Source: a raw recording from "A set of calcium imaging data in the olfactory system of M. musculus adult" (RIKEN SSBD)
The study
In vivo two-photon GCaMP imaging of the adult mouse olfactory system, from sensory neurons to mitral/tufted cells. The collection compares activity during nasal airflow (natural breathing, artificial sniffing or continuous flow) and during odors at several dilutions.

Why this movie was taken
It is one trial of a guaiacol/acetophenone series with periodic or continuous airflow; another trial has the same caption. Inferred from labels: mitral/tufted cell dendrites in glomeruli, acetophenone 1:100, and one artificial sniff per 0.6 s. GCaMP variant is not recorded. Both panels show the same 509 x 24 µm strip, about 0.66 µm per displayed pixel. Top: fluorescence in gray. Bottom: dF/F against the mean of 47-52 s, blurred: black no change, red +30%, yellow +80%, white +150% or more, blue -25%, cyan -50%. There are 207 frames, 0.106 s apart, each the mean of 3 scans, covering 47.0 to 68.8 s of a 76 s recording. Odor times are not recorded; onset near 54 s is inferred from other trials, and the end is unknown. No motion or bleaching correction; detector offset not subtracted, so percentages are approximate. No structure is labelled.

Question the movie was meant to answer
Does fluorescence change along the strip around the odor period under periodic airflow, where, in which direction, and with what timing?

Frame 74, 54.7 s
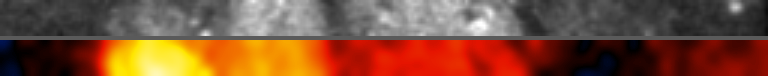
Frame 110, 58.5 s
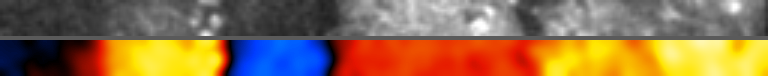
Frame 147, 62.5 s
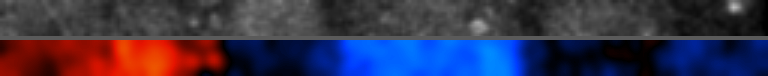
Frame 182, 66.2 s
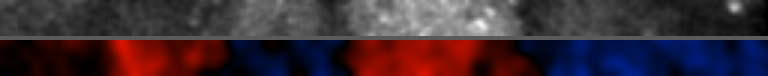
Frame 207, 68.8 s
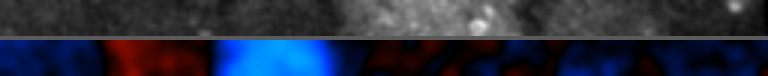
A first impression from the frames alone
One glomerulus switches airflow phase by about half a cycle at odor offset, not at odor onset. Seen: before odor the neighbour peaks nearly with the bright-spotted glomerulus. From the notes, its weak pulses still lead slightly during odor. After a flat deep trough near 61 s it peaks when the bright-spotted tufts are at their trough, and does so to the end. The bright-spotted glomerulus keeps its rhythm, so this is not a shift in the airflow clock. Inference: its drive may have two components per sniff, an early and a late one, with the early one selectively lost or inhibited after odor. A phase code carried by this glomerulus would then depend on recent odor history.

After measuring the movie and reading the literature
Smell's end flips one glomerulus's breathing rhythm
In one mouse brain field given steady artificial sniffs, one odor-processing unit that pulsed almost together with its neighbour before acetophenone pulsed nearly in opposition to it for about 8 seconds after the smell ended, in both of the two rhythmic-airflow trials; the cause is untested.

What is missing comes first. No valve trace, blank trial or second odor under rhythmic airflow is available, so the cause of this change is untested, and it rests on one glomerulus in one field.

What is seen is clear. Before odor the neighbour glomerulus (N) peaks about 60 ms after the bright-spotted one (B). During acetophenone it is first strongly excited, then fades, and its peaks come about 75 ms before B. After odor it peaks about 340 ms after B. In each of two trials, 13 of 13 post-odor sniffs are late, against none before or during odor. The change from before to after is 0.49 cycle in all 260 patches of N in both trials; comparing two halves of the pre-odor period gives none. Pulses from 62.5 s are at least as large as before odor. B, the far-left region and the right tufts return to their pre-odor timing, so the sniff clock did not shift. Averaging, motion and saturation cannot reverse one region against its neighbour.

The observation needs three corrections. N also shifts by almost a fifth of a cycle at odor onset. The switch happens somewhere within about 1.3 s when N is nearly silent and neighbouring light may contribute, so a jump and a quick drift look alike. And two regions with almost no earlier rhythm, O and its edge, also pulse late after odor.

The proposed mechanism is only partly supported. Late after odor N follows the far-left region's late waveform with no early part, but no late part is found before odor, the late pulses are larger than the originals, and an early part fits in the first second. In the same field under continuous airflow, N falls to a floor for seconds after acetophenone in two of two trials, but not after guaiacol. I infer a suppressed state in which airflow no longer excites N, and activity appears in the opposite part of the cycle. Against it, airflow phase is unrecorded, the lag keeps growing, and O shares the rhythm without being suppressed. Residual odor is the main rival.

The likely source paper could not be read, so this may be plotted there. The nearest paper opened, PMC13066794, reports inverted post-odor response patterns lasting seconds; reversed sniff phase is what remains unreported in what I could read.

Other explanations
1. Residual acetophenone giving a late, low-concentration or flow-pause response in odor-responsive glomeruli (about 30%). For: O acquires a late rhythm that decays; N and O both respond strongly at onset. Against: R, strongly odor-driven, gets none; N's late pulses grow to about 65 s while O's decline; N and O tonic levels go opposite ways after odor under continuous flow. Untested: no odor-clearance record.
2. Pre-existing early and late inputs, early one lost (first reader; about 15%). For and against as above; a masked, saturating late input is not excluded.
3. Out-of-focus light, motion, neuropil (about 5%). Possible for the weak pulses at 60.8-61.6 s. Against later: N stays late, amplitude 20-21, after subtracting all of O; motion at sniff frequency 0.8 displayed pixel or less.
4. Airflow clock, valve or flow-strength change (about 5%). Against: after odor B, L and T keep their pre-odor phases within about 0.03 cycle. A strength change that touches only N and O cannot be excluded without the valve trace.

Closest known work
Nearest opened: PMC13066794 (passages). Same: mouse bulb glomerular dendrite imaging, post-odor responses inverted relative to odor responses and lasting seconds. Differs: response vectors averaged over windows; the passages read report no sniff-phase reversal. Left as new: the reversed sniff phase of an existing airflow rhythm after odor, in one glomerulus.
PMC7378796 (passages): sniff locking and odor-evoked phase advance of putative mitral cells; resembles the onset advance, not the post-odor flip.
PMC3432043 (passages): membrane potential state and odor change the presence and sign of respiratory oscillations in rat mitral/tufted cells; a possible mechanism, not after odor in the passages read.
PMC4672005 (passages): response time course changes with concentration and adaptation, during odor.
PMC6397952 (passages): cells signalling concentration decrements by spike count per sniff.
PMC13116878 (passages): airflow-dependent basal glomerular activity.
PMC3027679 (passages): nasal flow rate reshapes odor response in rats.
PMC4585128 (not opened, opening): habituation reflects reduced peripheral input.

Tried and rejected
Data handling: each frame averages 3 scans over 0.106 s and the panel is lightly smoothed in space; that can blur pulses but would act equally before and after odor and cannot reverse one region against B. dF/F was not used; the gray panel was. No duplicated frames; no saturation in N, max 232-237. The clip ends at 68.8 of 76 s, with N still late and shrinking, so the end of the reversal is not seen. Trial 68 begins early, suggesting recovery between trials if it followed 67 (inference).
Control on the method: pre-odor halves give 0 of 260 patches changed.
Clock shift: rejected by L, T, B. B's fitted phase moves by 10-30 ms just after odor, and by 44-55 ms (main) and 115 ms (trial 68) in windows that straddle odor offset, where the fit is unreliable.
Gradual drift during odor: only -68 to -41 ms, rejected as the sole cause; fast drift during the silent gap is not excluded.
Bleed-through: rejected from 61.5 s, not before.
Hidden late component before odor: regression found none, though the same regression finds it after odor. During odor the regression fits poorly (R2 0.69-0.71, negative late coefficient), so that model is incomplete.
One folded plot for N in a check is jagged because amplitude changes between sniffs; windowed fits used instead.

